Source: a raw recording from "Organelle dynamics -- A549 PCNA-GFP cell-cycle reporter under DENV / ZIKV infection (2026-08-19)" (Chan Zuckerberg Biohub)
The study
Live A549 human lung adenocarcinoma cells, endogenously tagged with PCNA-GFP, were left uninfected or infected with Dengue or Zika virus at MOI 5 (70,000 cells seeded per well) and imaged in 3D every 30 min on the mantis correlative label-free and light-sheet microscope. Each condition has 25 fields from one well.

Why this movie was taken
It is one of many control fields for comparison with the infected wells; nobody chose it for what it shows, and it may be uneventful. Left panel: PCNA-GFP fluorescence (white), a reporter of DNA replication foci and so of S phase. Right panel: label-free phase of the same field, one plane. 67 frames, from 5 h to 38 h after the other wells were infected; 0.227 µm per pixel. No virus was added here, and no channel marks infection. The fluorescence is a projection that may not span the cells' whole depth, reduced in size and shown at gamma 0.55 with fixed contrast; the brightest parts can saturate. Bleaching, drift and focus are uncorrected. Fields of one well can overlap, so they are not independent replicates.

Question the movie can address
How do PCNA-GFP level and pattern, and the cells' shape, number and division, behave over time without infection?

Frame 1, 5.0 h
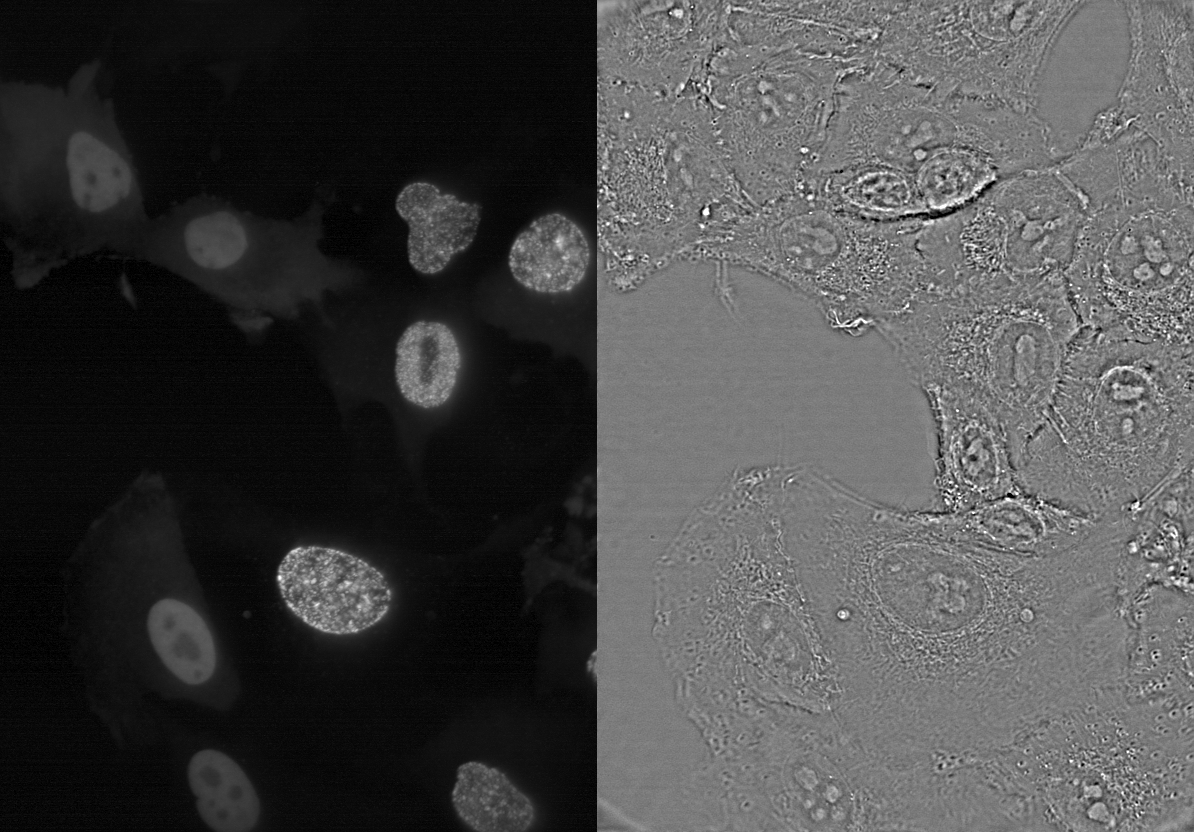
A549 cells are spread as an epithelial-like sheet around a cell-free gap, and their cell-cycle position can be read from PCNA, the sliding clamp that holds DNA polymerases on the template. In G1 and G2 PCNA is mostly dispersed through the nucleoplasm; in S phase it gathers at replication sites, classically as many fine foci early, then at the nuclear and nucleolar edges, then as fewer large foci late. This uninfected field gives the baseline for replication, division and cell shape against which the Dengue and Zika wells can be judged.

The population is asynchronous. Five nuclei are replicating DNA, with PCNA in foci. The oval one beside the gap has dense, fine foci that spare its nucleolus, suggesting early S; the largest has foci along its rim and in interior clusters, probably mid S. Four others hold smooth PCNA with dark nucleoli, so they are outside S, though one frame cannot separate G1 from G2. Their cytoplasm also carries faint signal.

Several nuclei clear in phase, including a compact touching pair, show little or no PCNA-GFP; they may lack the tag, express little, or lie outside the projected depth. No cell is visibly in mitosis, and cells bordering the gap extend thin, ruffled margins.

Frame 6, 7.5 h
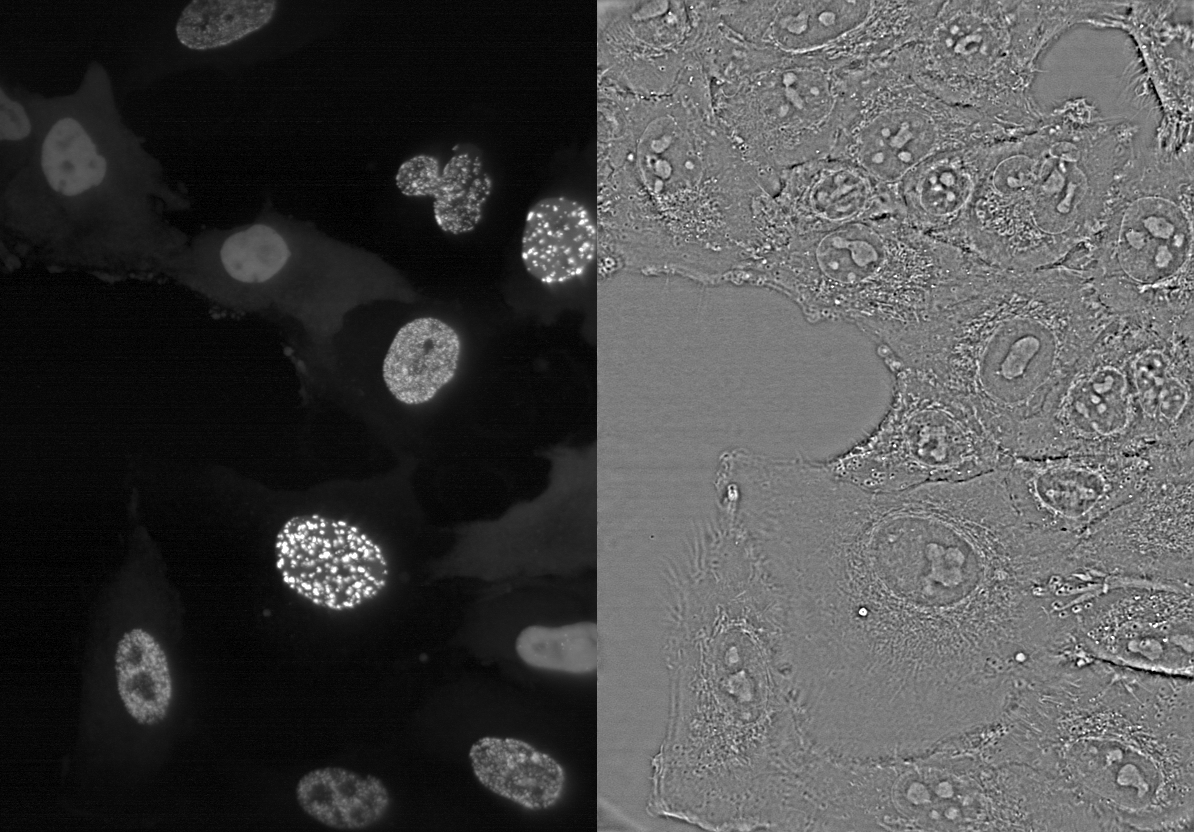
The cells are moving through S phase on separate clocks. The large nucleus beside the gap and the one at the far side from it consolidate PCNA from many small foci into fewer, larger, brighter ones, steadily over 2.5 h. This probably marks a shift from mid to late S, as clustered heterochromatin domains replicate. A nucleus at the field edge is further on: its large foci, bright at 7.0 h, have mostly dissolved by 7.5 h, so it is finishing S. The fine-speckled nucleus at the gap stays early S. The elongated cell at the lower gap edge, smooth through 5.5 h, has foci by 6.0 h, and a bottom nucleus follows by 7.0 h: both were in G1 and have now entered S. Two upper nuclei remain smooth.

A cell without visible PCNA-GFP contracts by 6.0 h, becomes two rounded daughters by 6.5 h, and these re-spread with nucleoli by 7.0 h. Its lack of signal even when rounded favours absent or low tag expression. The earlier compact pair also flattens and separates, consistent with recent sisters. The lobed nucleus deepens its clefts, with foci in its main lobes but few in a small dim bulge.

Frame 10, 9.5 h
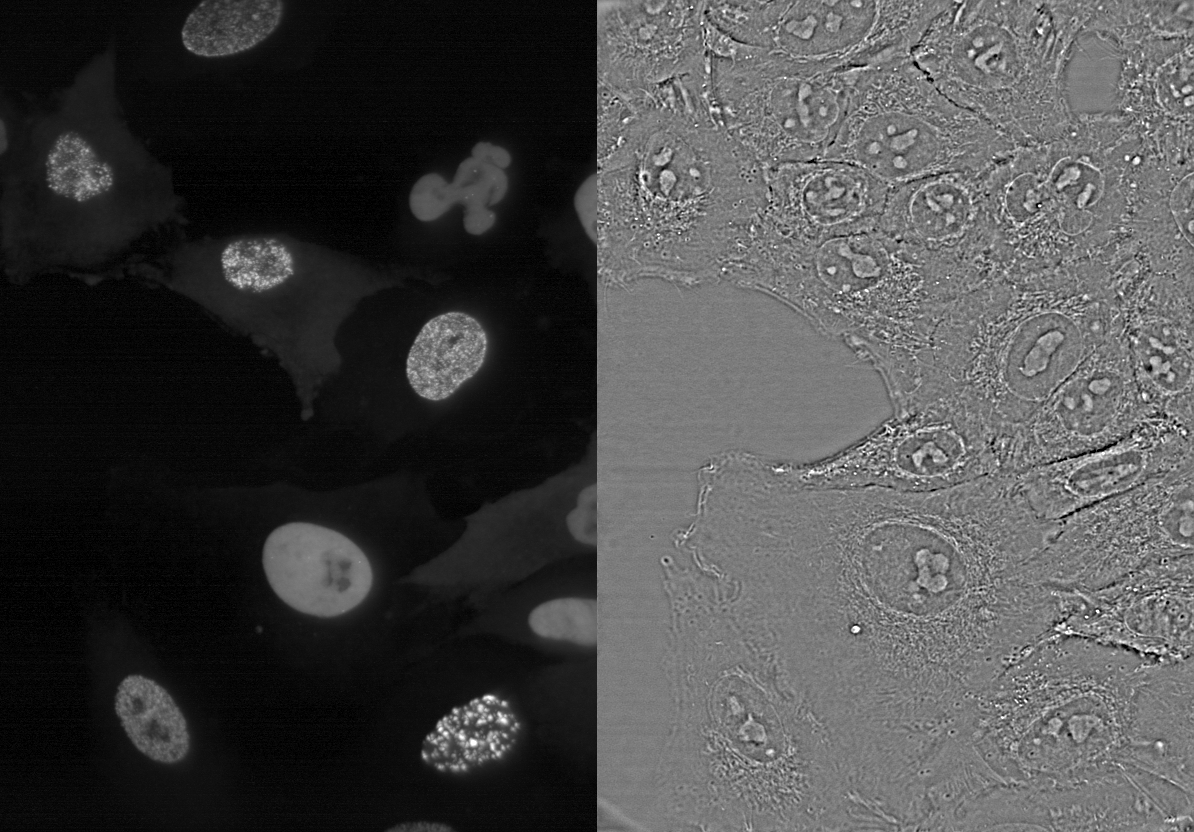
Three nuclei finish DNA replication in this interval, and two others begin it. In the large nucleus beside the gap, the bright late-S foci mostly dissolve between 7.5 and 8.0 h. The last specks fade by 9.5 h, leaving smooth PCNA around dark nucleoli: entry into G2. The once-dark nucleoplasm between the foci brightens as they vanish, so PCNA is probably being unloaded from finished DNA (known to involve the ATAD5 complex [PMC6546911]) and redistributed, rather than destroyed. The nucleus at the far side makes the same switch by 8.0 h. The lobed nucleus follows between 9.0 and 9.5 h, its lobes clearing out of step: the small bulge is already smooth at 8.0 h.

The two smooth upper nuclei were therefore in G1: one shows faint spots at 8.5 h and dense foci by 9.0 h, the other clear foci by 9.5 h. The lower nucleus consolidates its foci toward late S, while the oval one keeps fine foci. No tagged cell enters mitosis. An edge cell without visible PCNA-GFP contracts beside the small upper gap around 7.5 to 8.0 h and re-spreads, too little in view to call a division, and spreading neighbours narrow that gap.

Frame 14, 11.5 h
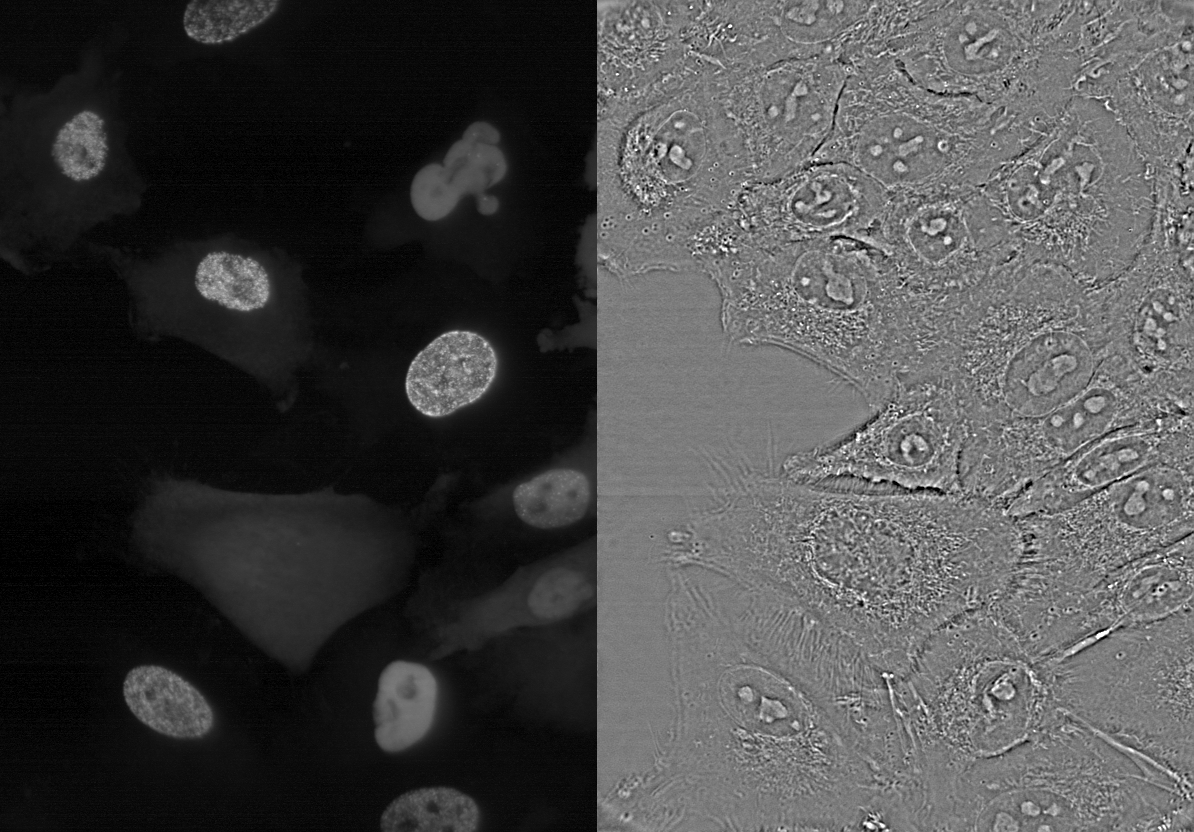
The large G2 cell beside the gap enters mitosis. Its PCNA stays nuclear through 11.0 h, then fills the whole cell at 11.5 h as the nuclear outline and nucleoli disappear in phase and the cell margins pull in. Nuclear-envelope breakdown best explains this release. It comes 2 to 3.5 h after its late-S foci faded, which supports the earlier G2 call.

Two cells that also left S phase early divide on a similar schedule. The edge cell that cleared its foci at 7.5 h is rounded with dispersed PCNA at 10.0 h, appears as a rounded pair at 10.5 h, and by 11.0 h a visible daughter has flattened and regained a faint nuclear PCNA signal, probably by re-import. The far-side nucleus, smooth since 8.0 h, loses nuclear confinement at 10.5 h and looks rounded at 11.0 h at the field edge. A corner cell without visible PCNA-GFP rounds on retraction fibres at 10.5 to 11.0 h, probably for mitosis.

The lower nucleus loses its large foci between 9.5 and 10.0 h, and the last specks fade by about 11.0 h, marking entry into G2. The oval nucleus gains rim foci, suggesting mid S, while a smooth neighbour to the dividing cell shows fine foci at 11.5 h, probably starting S. Spreading cells close the small upper gap.

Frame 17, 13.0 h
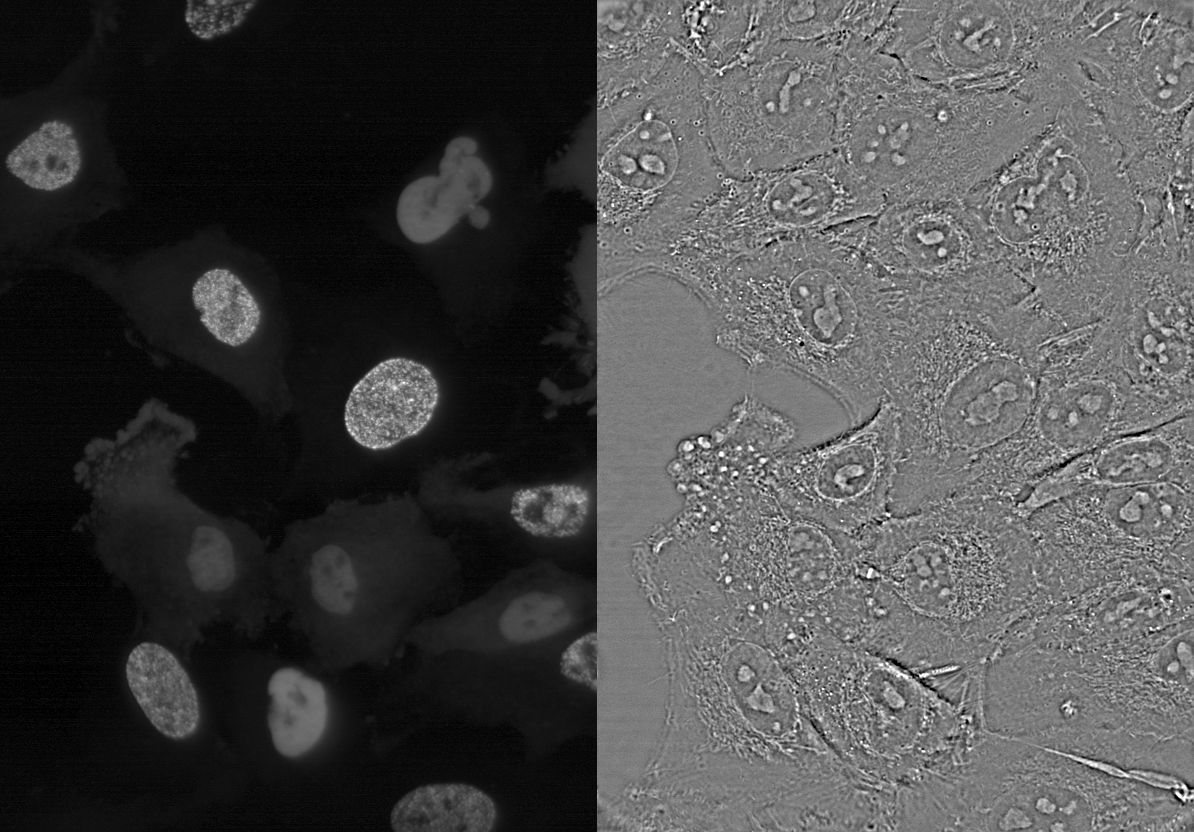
The large cell completes mitosis, handing its diluted PCNA on to two daughter nuclei. At 12.0 h it has contracted onto retraction fibres, and two parallel bands exclude PCNA: separated chromatid sets in anaphase, no more than 1 h after nuclear confinement was lost. Blebs cluster at its ends, where they probably vent cortical pressure as the middle constricts. By 12.5 h there are two cells, each with faint nuclear PCNA, so envelopes are resealing and import has resumed. At 13.0 h the nuclei are rounder with dark nucleoli, but much PCNA is still cytoplasmic. Both daughters re-spread; the gap-side one loses many of its blebs and pushes a ruffled margin into free space, so the blebbing was not death.

The neighbour's fine foci become strong by 12.5 h, confirming S entry. The oval nucleus keeps rim foci and gains brighter interior clusters, while the lobed and lower nuclei remain smooth, consistent with G2. The earlier edge-cell daughter's nucleus enlarges and its PCNA strengthens, without foci, as expected in G1.

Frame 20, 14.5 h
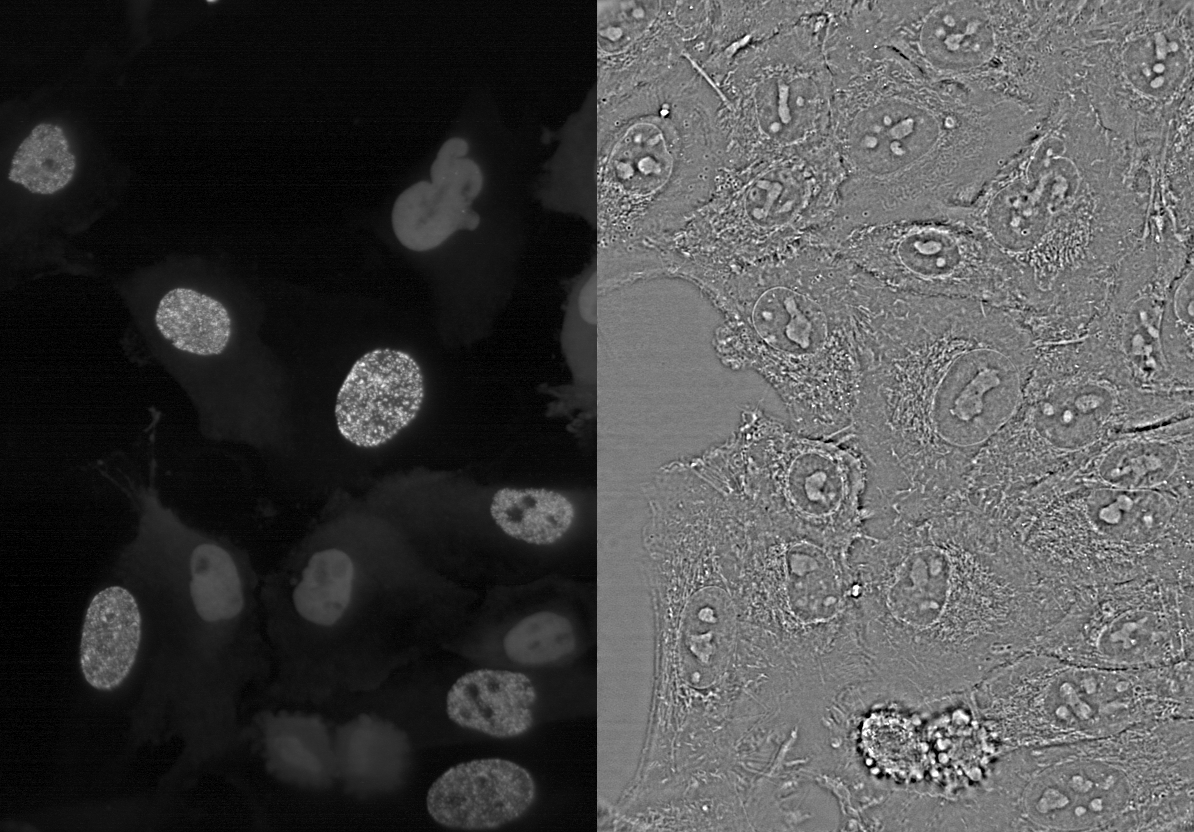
The lower G2 cell goes through mitosis, repeating the sequence seen in its neighbour. At 13.5 h it is already pulling in its margins while PCNA remains in a smaller, indented nucleus. By 14.0 h it is a sphere tethered by retraction fibres, with PCNA dispersed throughout after envelope breakdown. By 14.5 h cytokinesis has produced two heavily blebbing halves. Breakdown came about 2.5 to 3 h after its last S-phase specks faded. The lobed nucleus, smooth since 9.5 h, still has not divided, so G2 length varies, or it may be delayed by its abnormal shape.

The first mitotic cell's daughters enlarge their nuclei and concentrate PCNA there without foci, as expected in G1 with continued import. The gap-side daughter abandons its ruffled protrusion, which collapses to thin fibres by 14.5 h, while the elongated S-phase cell beside it shifts along the gap edge.

The bright oval nucleus coarsens its foci as the nucleoplasm between them darkens, suggesting progress from mid toward late S.

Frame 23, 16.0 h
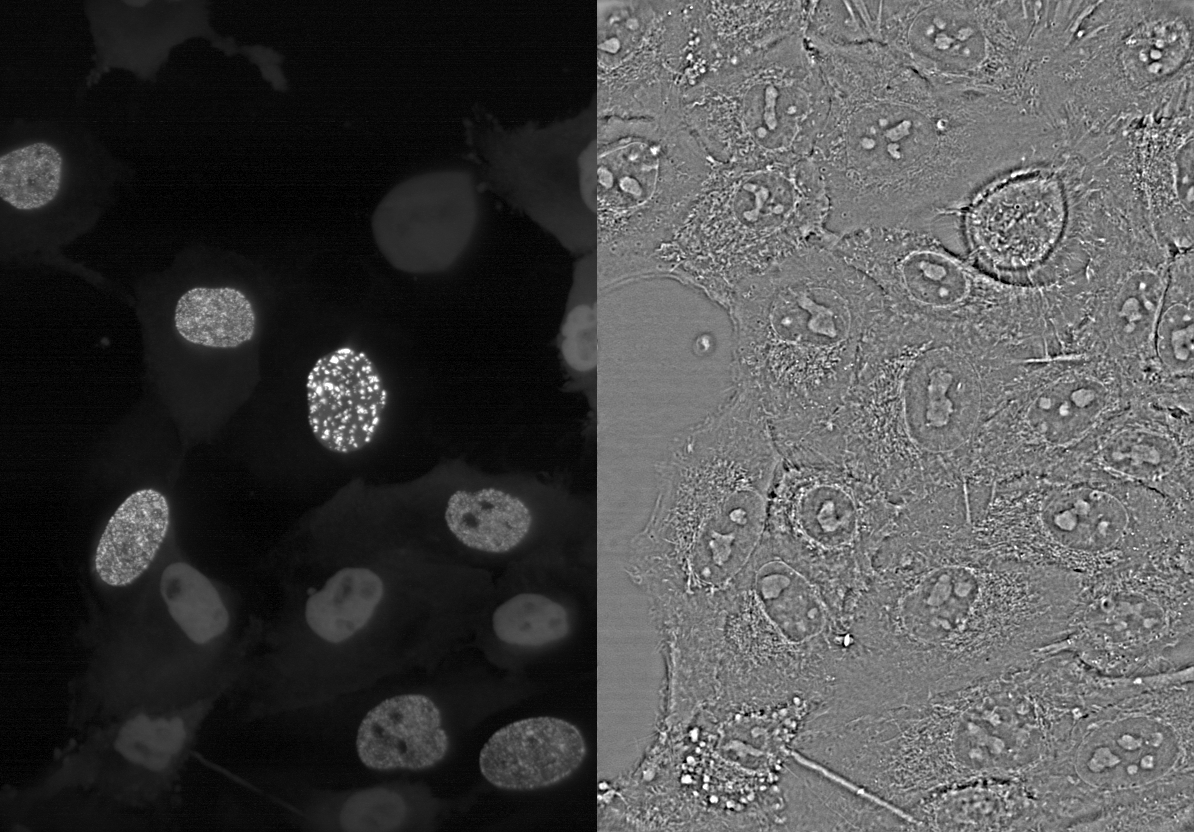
The lobed cell finally divides, ending the longest G2 seen so far. Its PCNA is still confined to the lobed nucleus at 15.5 h, though nucleoli are already fading in phase. By 16.0 h the cell has rounded on retraction fibres with PCNA throughout, so the nuclear envelope has broken down. That is 6.5 to 7 h after its replication foci cleared, against 2 to 3.5 h in the others. The odd nuclear shape or a checkpoint may have lengthened G2, but nothing here reports either, and neither prevented mitosis; segregation is still to be seen.

The lower cell's daughters crawl apart from 15.0 h, one still heavily blebbed. A thin straight thread joins them, with a dense dot midway by 16.0 h: probably the intercellular bridge and its midbody, stretched before abscission. Both re-import PCNA faintly.

The bright oval nucleus reaches late S: its foci become larger and fewer while the nucleoplasm darkens, as PCNA concentrates on clustered late-replicating domains. It has been replicating for at least 11 h. The first mitotic cell's daughters stay smooth, still consistent with G1.

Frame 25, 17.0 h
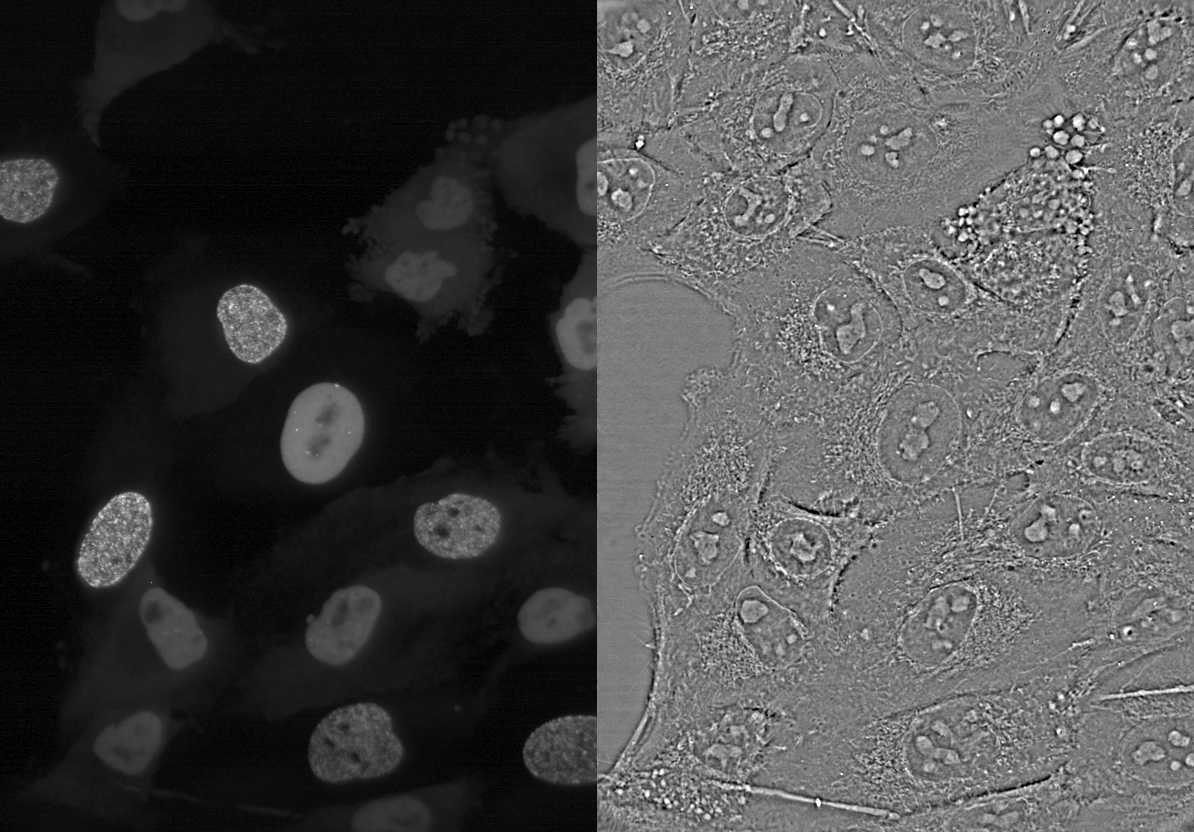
The bright oval nucleus finishes replicating its DNA. Its large late-S foci mostly dissolve by 16.5 h, leaving scattered sites at the rim and around the nucleoli, and only a few specks remain at 17.0 h. PCNA evens out through the nucleoplasm, which brightens, supporting unloading and redistribution as the cell approaches G2. Its S phase has lasted at least 11.5 h.

The lobed cell does segregate its chromosomes: at 16.5 h it is elongated and blebbing, with bands excluding PCNA, and by 17.0 h two irregular daughter nuclei are re-importing PCNA while the cells re-spread. The long G2 therefore ended in a two-way division, though this cannot show that segregation was accurate.

Both smooth nuclei assigned to the first mitotic cell's daughters gain faint specks at 17.0 h, possibly the start of S phase. One carries a small PCNA-containing body at its edge, seen there since about 14.5 h, only 2 h after cytokinesis; it is probably a micronucleus left by that mitosis, though a nuclear bleb is possible. The blebbed daughter of the lower cell flattens, yet its intercellular thread persists, so abscission is probably incomplete.

